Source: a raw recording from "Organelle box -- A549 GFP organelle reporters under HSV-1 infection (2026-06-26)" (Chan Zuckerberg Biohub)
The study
Live A549 human lung adenocarcinoma cells, each well carrying one GFP-tagged organelle marker, are left uninfected or given mCherry-tagged herpes simplex virus 1 (HSV-1) at MOI 3 and filmed on a spinning-disk confocal.

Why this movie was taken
It is one of 32 infected fields (wells B3, C3) with this marker, alongside 9 uninfected fields (well A3), in a collection imaging several organelle reporters during infection; it was not chosen for what it shows. Top left: GFP-tagged SLC3A2, a plasma membrane marker (maximum projection, which may not span the cells' depth). Top right: label-free phase reconstructed from brightfield, one plane. Bottom left: viral mCherry, which fills infected cells, one plane. Bottom right: Hoechst (DNA), one plane. Seven frames, at 0, 3, 6, 9, 12, 15 and 18 h after virus was added; 0.352 µm per pixel. Cells can move, divide or detach unseen between frames. Fluorescence is shown at gamma 0.7 with fixed contrast, and bright parts can saturate; bleaching, drift and focus are uncorrected. Fields of one well may overlap and are not independent replicates.

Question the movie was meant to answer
Over 18 h after virus is added, what, if anything, changes in the plasma membrane marker, cell shape, nuclei and viral mCherry signal, and when, compared with uninfected fields?

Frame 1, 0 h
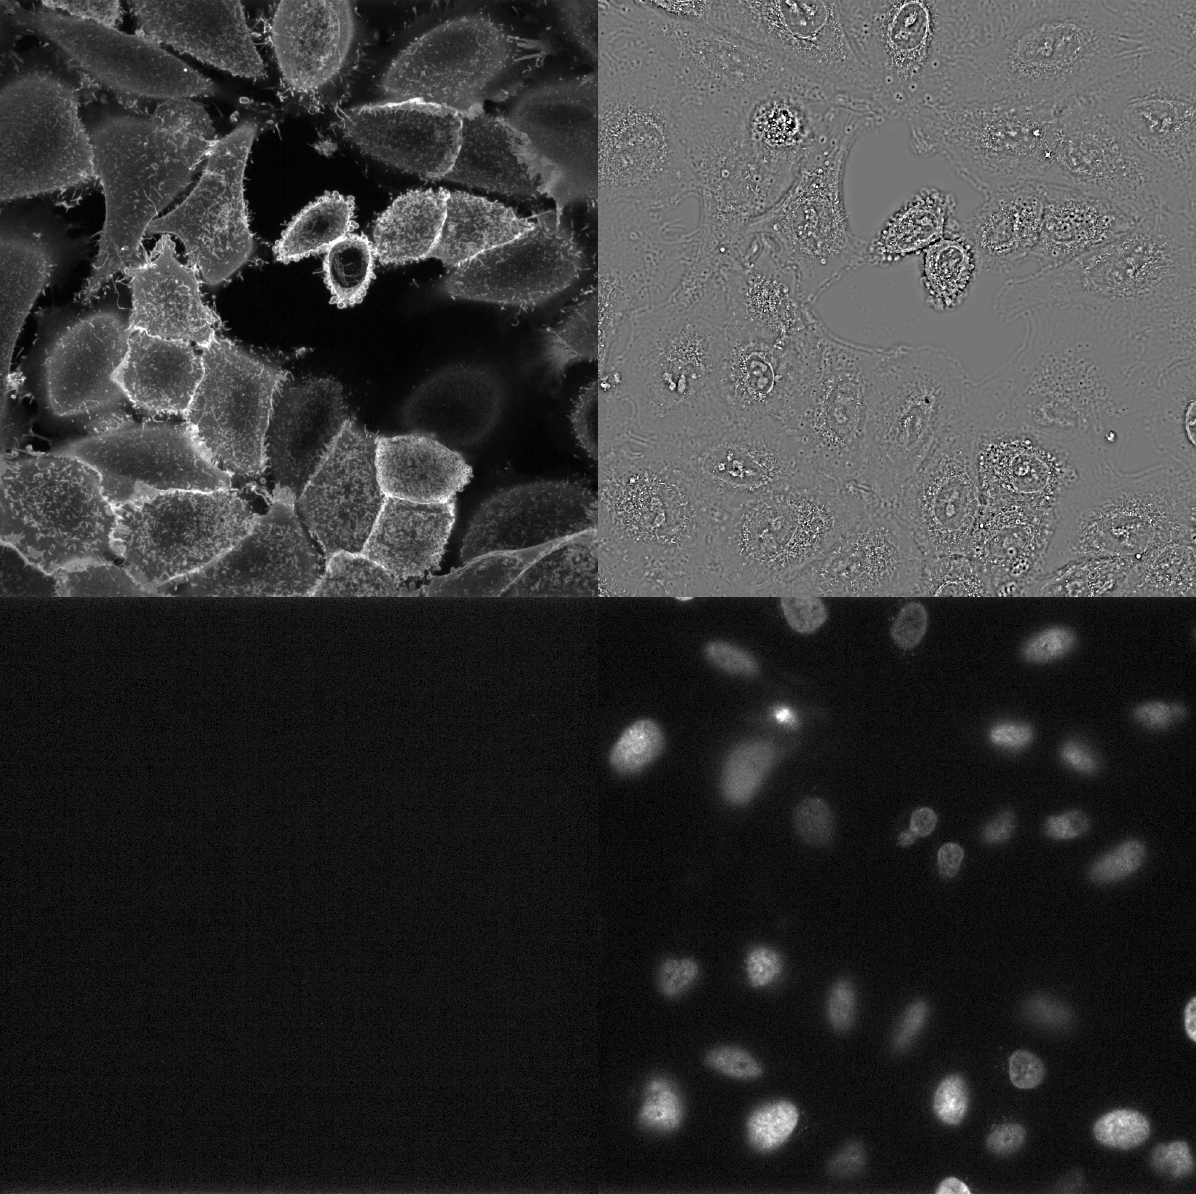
These are A549 lung epithelial cells, spread in a patchy monolayer with lamellae and neighbour contacts. SLC3A2 (CD98hc) is a single-pass surface glycoprotein that pairs with amino acid transporters such as LAT1 and binds β-integrins, so its GFP tag outlines the plasma membrane and can report changes in surface shape or trafficking. HSV-1 normally fuses with the cell and sends its genome into the nucleus, where viral genes are expressed in sequence and DNA is replicated. mCherry should therefore rise only once a cell makes viral protein. At MOI 3, about 95% of cells would receive an infectious particle if delivery were random.

For now the cells look uninfected: mCherry is at background, as expected before viral expression, though this cannot show whether virions have bound. SLC3A2 covers short, microvillus-like projections and fine edge protrusions, and is brightest at contacts, where two membranes lie side by side. Its level varies between cells, through expression, cell height or both. Most nuclei are smooth ovals, and phase resolves nucleoli in many.

A few cells are already abnormal: two compact, strongly labelled cells in the gap have small nuclei, one with a fragment beside it, and a rounded body elsewhere holds condensed DNA, probably a dying cell. These predate any viral effect and must not be counted as one later.

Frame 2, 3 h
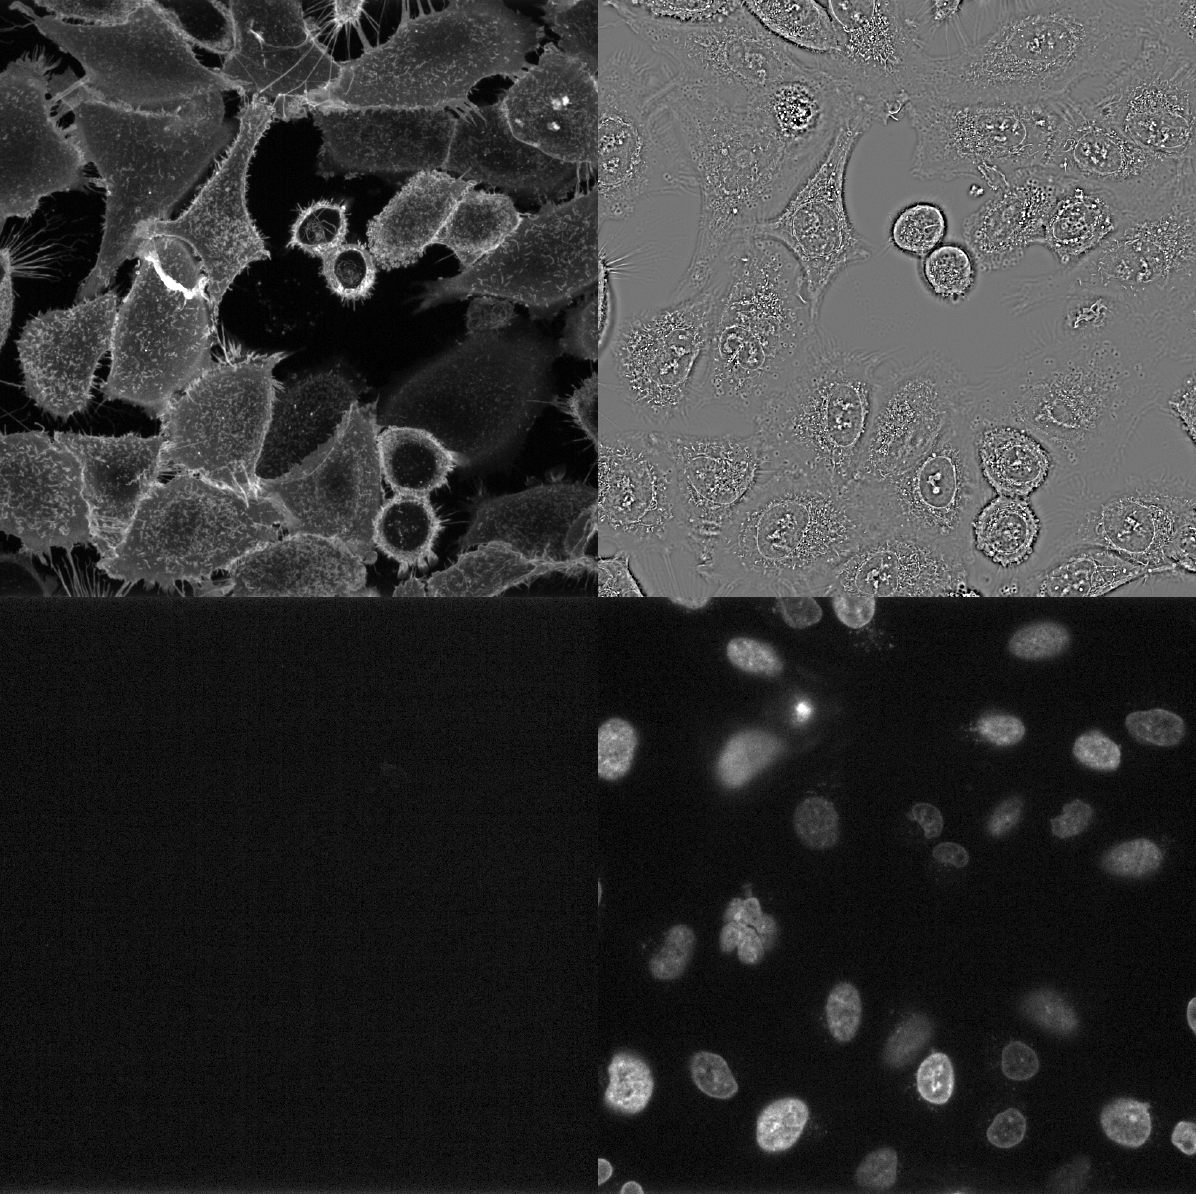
The cells are withdrawing edges and loosening contacts before any clear mCherry expression. At several margins, cells have pulled back and left fans of SLC3A2-coated retraction fibres, formed when adhesions hold while the edge withdraws. Many straight, bright contacts have loosened; two membranes separating could dim them without loss of SLC3A2. One contact instead has become an intense band, probably folded or overlapping membrane. Over the same three hours, cells in three uninfected fields spread and covered more area without such retraction, whereas this and two other infected fields lost cover. That links the change to receiving virus, probably through entry or early viral functions, although the inoculum itself or a difference between wells could contribute.

A neighbouring pair that was flat has rounded, and the compact pair in the gap, already abnormal, is rounder still. The newly rounded cells keep intact, uncondensed nuclei, which argues against mitosis. Their hollow SLC3A2 rings probably reflect taller cells whose tops lie outside the projection.

A few nuclei, including those of both rounded pairs, are already paler inside with a brighter rim, a hint of early nuclear remodelling, though sharper focus than at 0 h contributes. One nucleus looks multilobed, perhaps overlapping nuclei or abnormal division, as also occurs in uninfected fields; fusion is not shown. A faint mCherry patch is too weak to call.

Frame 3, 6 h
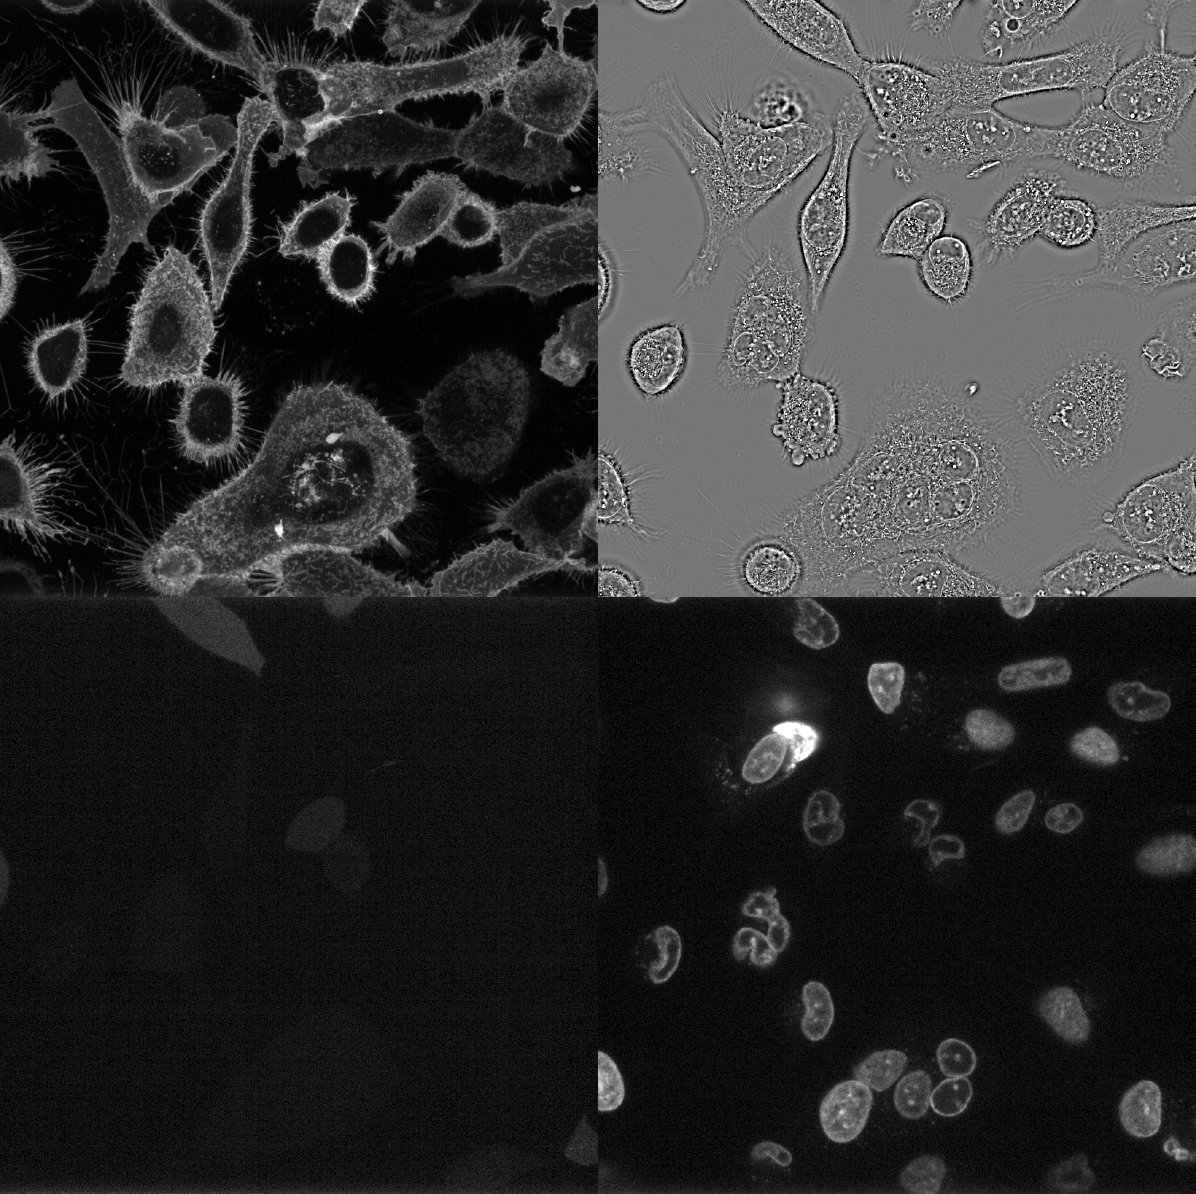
Infection has now become visible: viral protein is accumulating, the monolayer is breaking up, and some cells have probably fused. mCherry is faint but cell-shaped in a spindle cell, the compact pair in the gap and several edge cells, so expression is uneven. Many cells have shrunk into spindles or rounded forms, leaving SLC3A2-coated retraction fibres where neighbours lay, a sign of actin and adhesion remodelling.

One large cell now encloses about five clustered nuclei within a single SLC3A2 outline. The rounded pair has gone from beside it, and two of the nuclei may be theirs. HSV-1 glycoproteins at the surface can drive such fusion, though the merging itself went unseen. Bright SLC3A2 tangles over these nuclei may be folded or internalised membrane from the lost contacts.

Several nuclei have become crescents or thin-rimmed rings, as when viral replication compartments push chromatin outward; those compartments are not labelled. The compact pair has partly elongated, so its rounding was not terminal.

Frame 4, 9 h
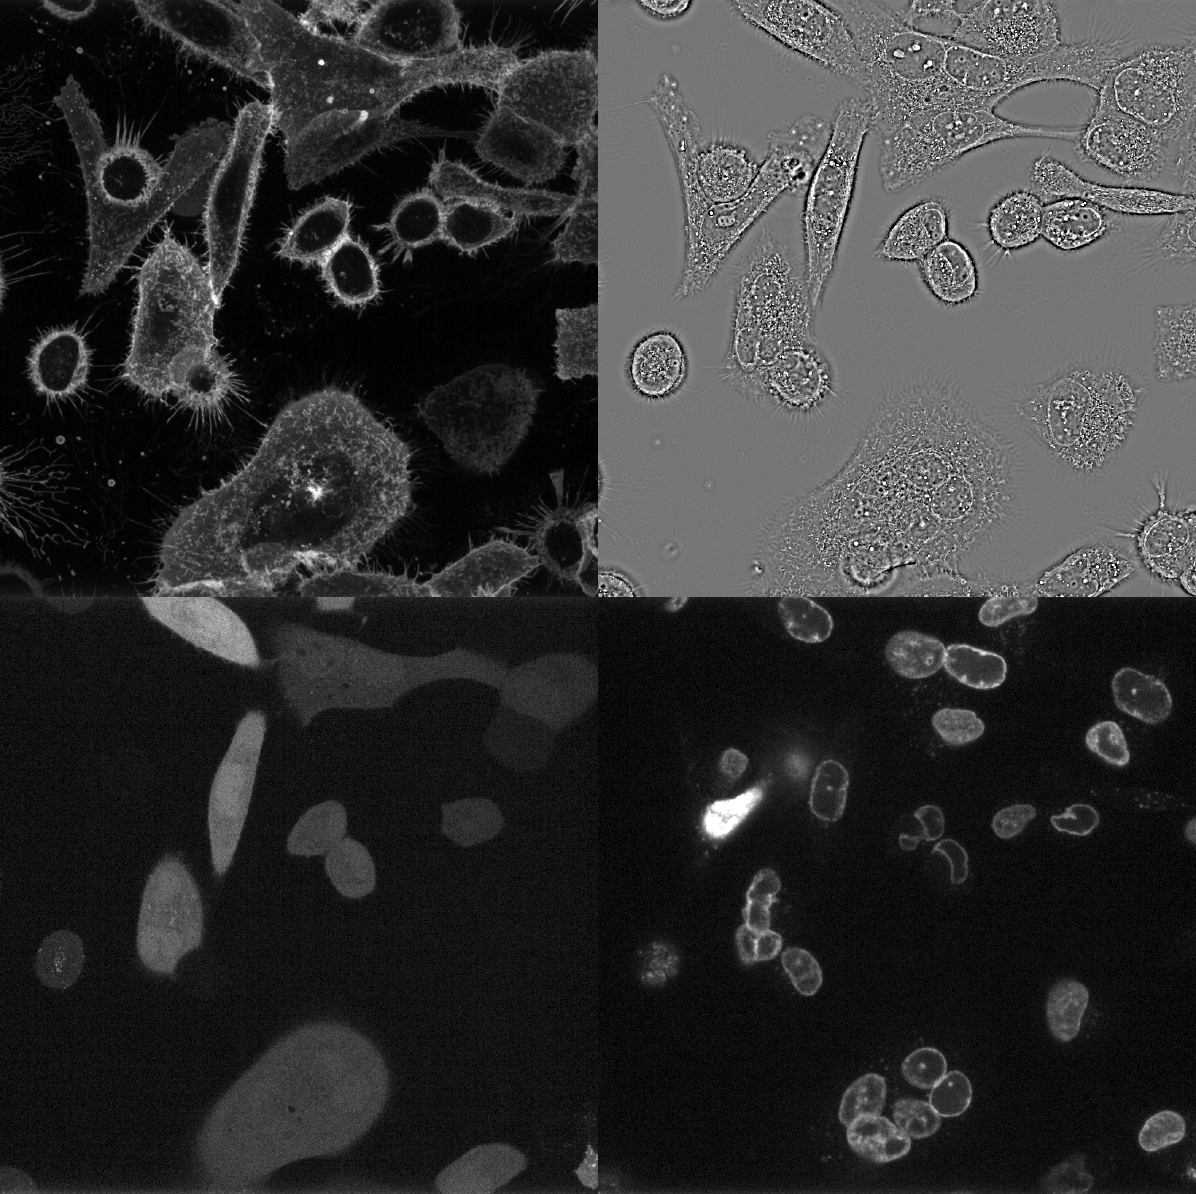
Viral gene expression has moved from onset to strong accumulation, and nuclear remodelling has deepened alongside it. mCherry rises sharply in the two spindle cells and their broader neighbour, and also in the compact pair, while the isolated dim-SLC3A2 cell, several rounded cells and the flat left-hand cell stay at or near background, so infection is asynchronous or incomplete. The central spindle's nucleus has gone from lobed to a thin DNA rim around a dark interior with a single dot, and others are doing the same. Host chromatin is probably being pushed outward by expanding replication compartments; in other work this marginalisation deepens gradually as those compartments grow (PMC6832731).

mCherry fills the multinucleate cell evenly, which fits one shared cytoplasm, and its SLC3A2 tangles have shrunk to a compact cluster. Above, a continuous mCherry-positive sheet spans at least two nuclei where separate cells lay, probably a second fusion. At left, a rounded cell lies over the flat cell, beside an exceptionally Hoechst-bright nucleus, so two cells still occupy that site.

One left-hand cell's crescent nucleus is now speckled, from chromatin breakup or a shift out of focus. SLC3A2 over the multinucleate cell is as strong as at 6 h, with no general loss from the surface in this interval.

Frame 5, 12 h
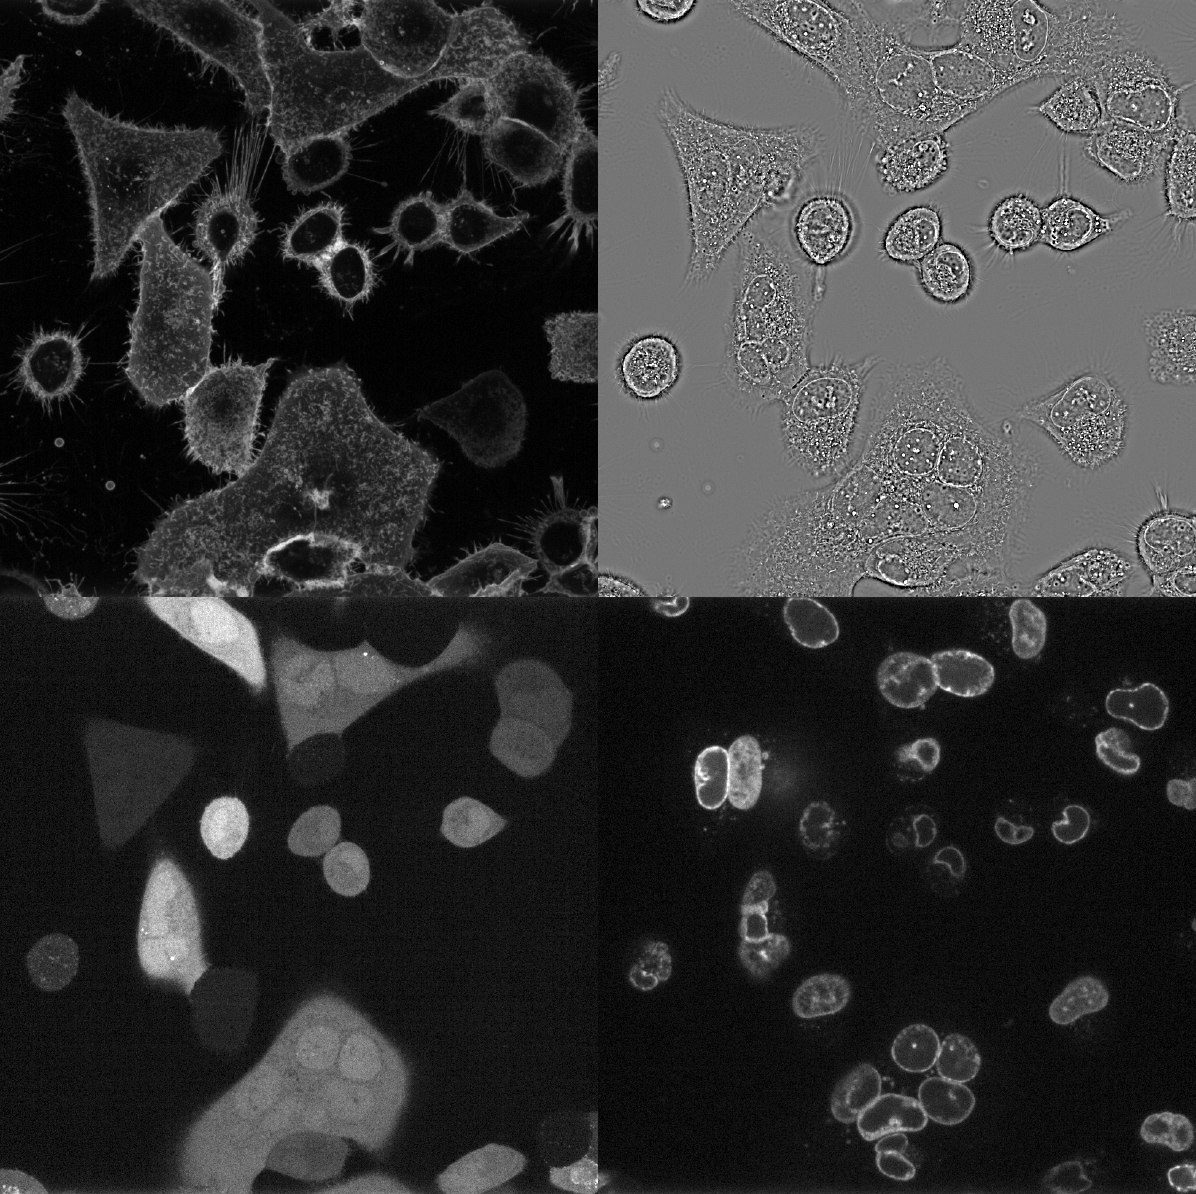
Viral protein keeps accumulating as infected cells lose their grip on the substrate. The central spindle has collapsed into a round body, leaving long SLC3A2-coated retraction fibres. Its greater height could concentrate mCherry in one plane, but mCherry also about doubles in the spread multinucleate cell, so expression is truly increasing. Nuclei in the multinucleate cell and the upper sheet now exceed their cytoplasm in mCherry, through nuclear uptake or because the surrounding cytoplasm is thin; two of the five are clearly brightest.

The large syncytium still holds about five nuclei, but beside it a cell with its own SLC3A2 border and mCherry level remains unfused. At left, where a rounded cell lay over a flat one, two nuclei now share one triangular, faintly mCherry-positive outline. One is brightly rimmed and may be the nucleus that was exceptionally Hoechst-bright. This is probably a third fusion, though respreading and overlap could look similar.

The compact pair's nuclei remain thin crescents, as they were in earlier frames, consistent with sustained chromatin displacement. One rounded cell has respread with only faint mCherry, and the isolated dim-SLC3A2 cell shows at most a trace. Dark or dim cells may be infected below detection, so neither rounding nor darkness settles a cell's infection status. SLC3A2 still coats strongly infected surfaces but has begun to dim over the multinucleate cell, its broader neighbour and the upper sheet.

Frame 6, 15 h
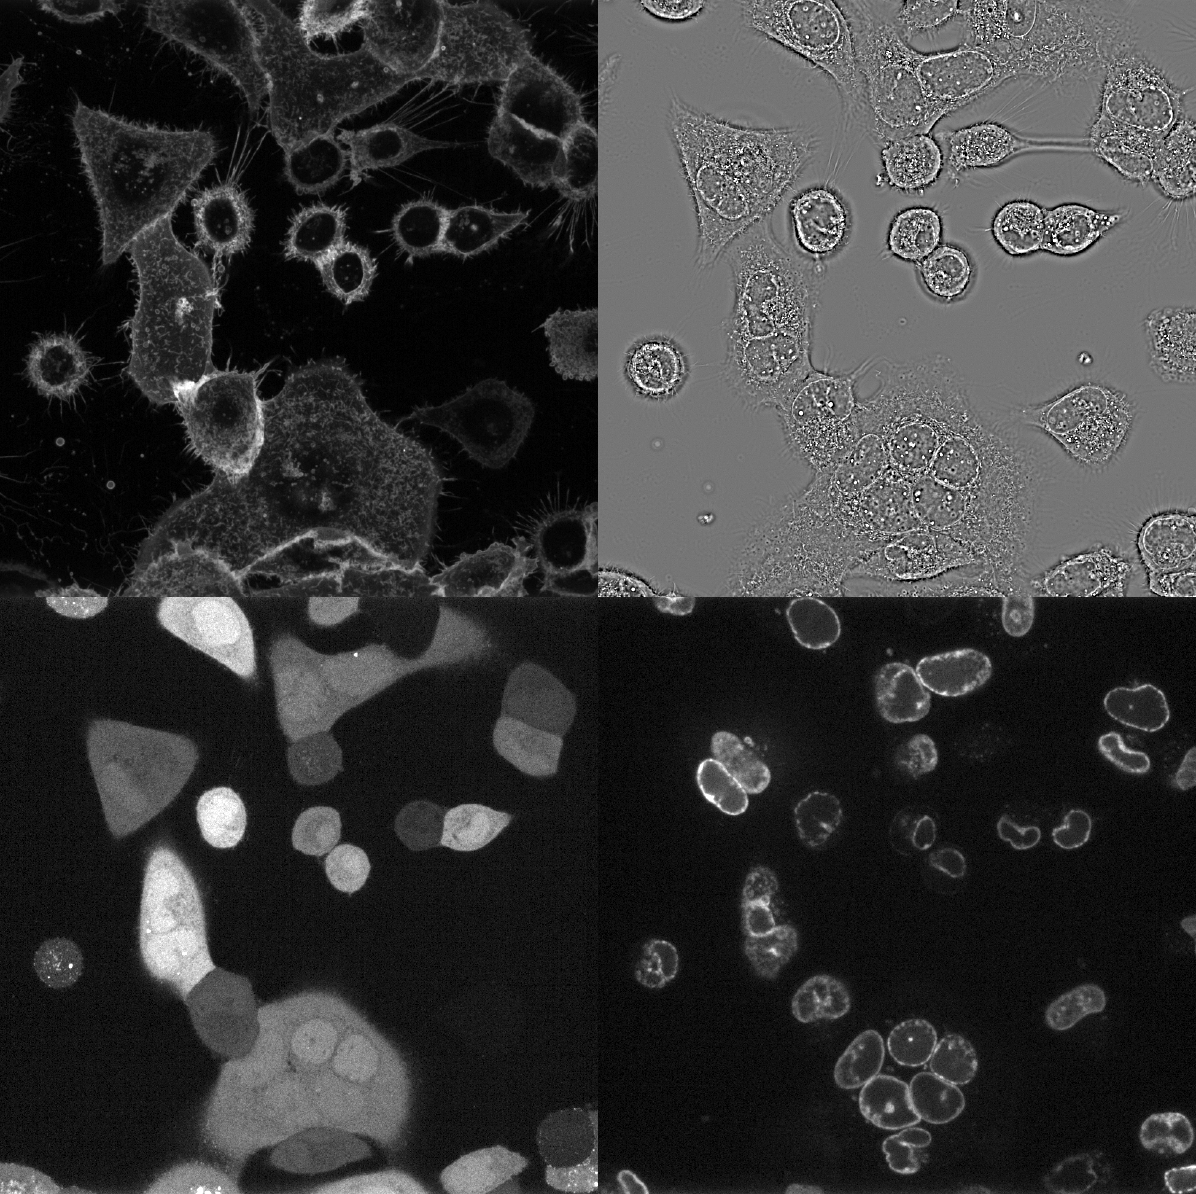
Viral expression is now reaching cells that lagged, so much of the earlier darkness was delay. mCherry about doubles in the triangular cell and rises about threefold in the rounded partner of the pear-shaped cell, the cell under the upper sheet and the one against the large syncytium. The partner already had a crescent nucleus while nearly dark at 12 h, so nuclear remodelling can be visible before much mCherry is. Late entry, low dose or secondary spread could each explain the lag; in other HSV-1 cultures, reporter onset already varied by more than 3 h between cells infected together (PMC5671993). The isolated dim-SLC3A2 cell is now faintly but clearly outlined by mCherry, although its chromatin has changed little.

Sharp mCherry steps persist between touching cells, including the newly overlapping syncytium and its neighbour, so contact has not led to fusion there. SLC3A2 brightens along that neighbour's margins, probably where membranes overlap or fold. A new compact SLC3A2 cluster over the strongly infected multinucleate or multilobed cell suggests folded or internalised membrane. Elsewhere on spread infected cells the surface signal is falling: over the large syncytium its typical level is about a third below that at 9 h, through internalisation, reduced replacement or spreading. One mCherry-dark cell trails a long SLC3A2-coated tail, so infected-field cells can still move.

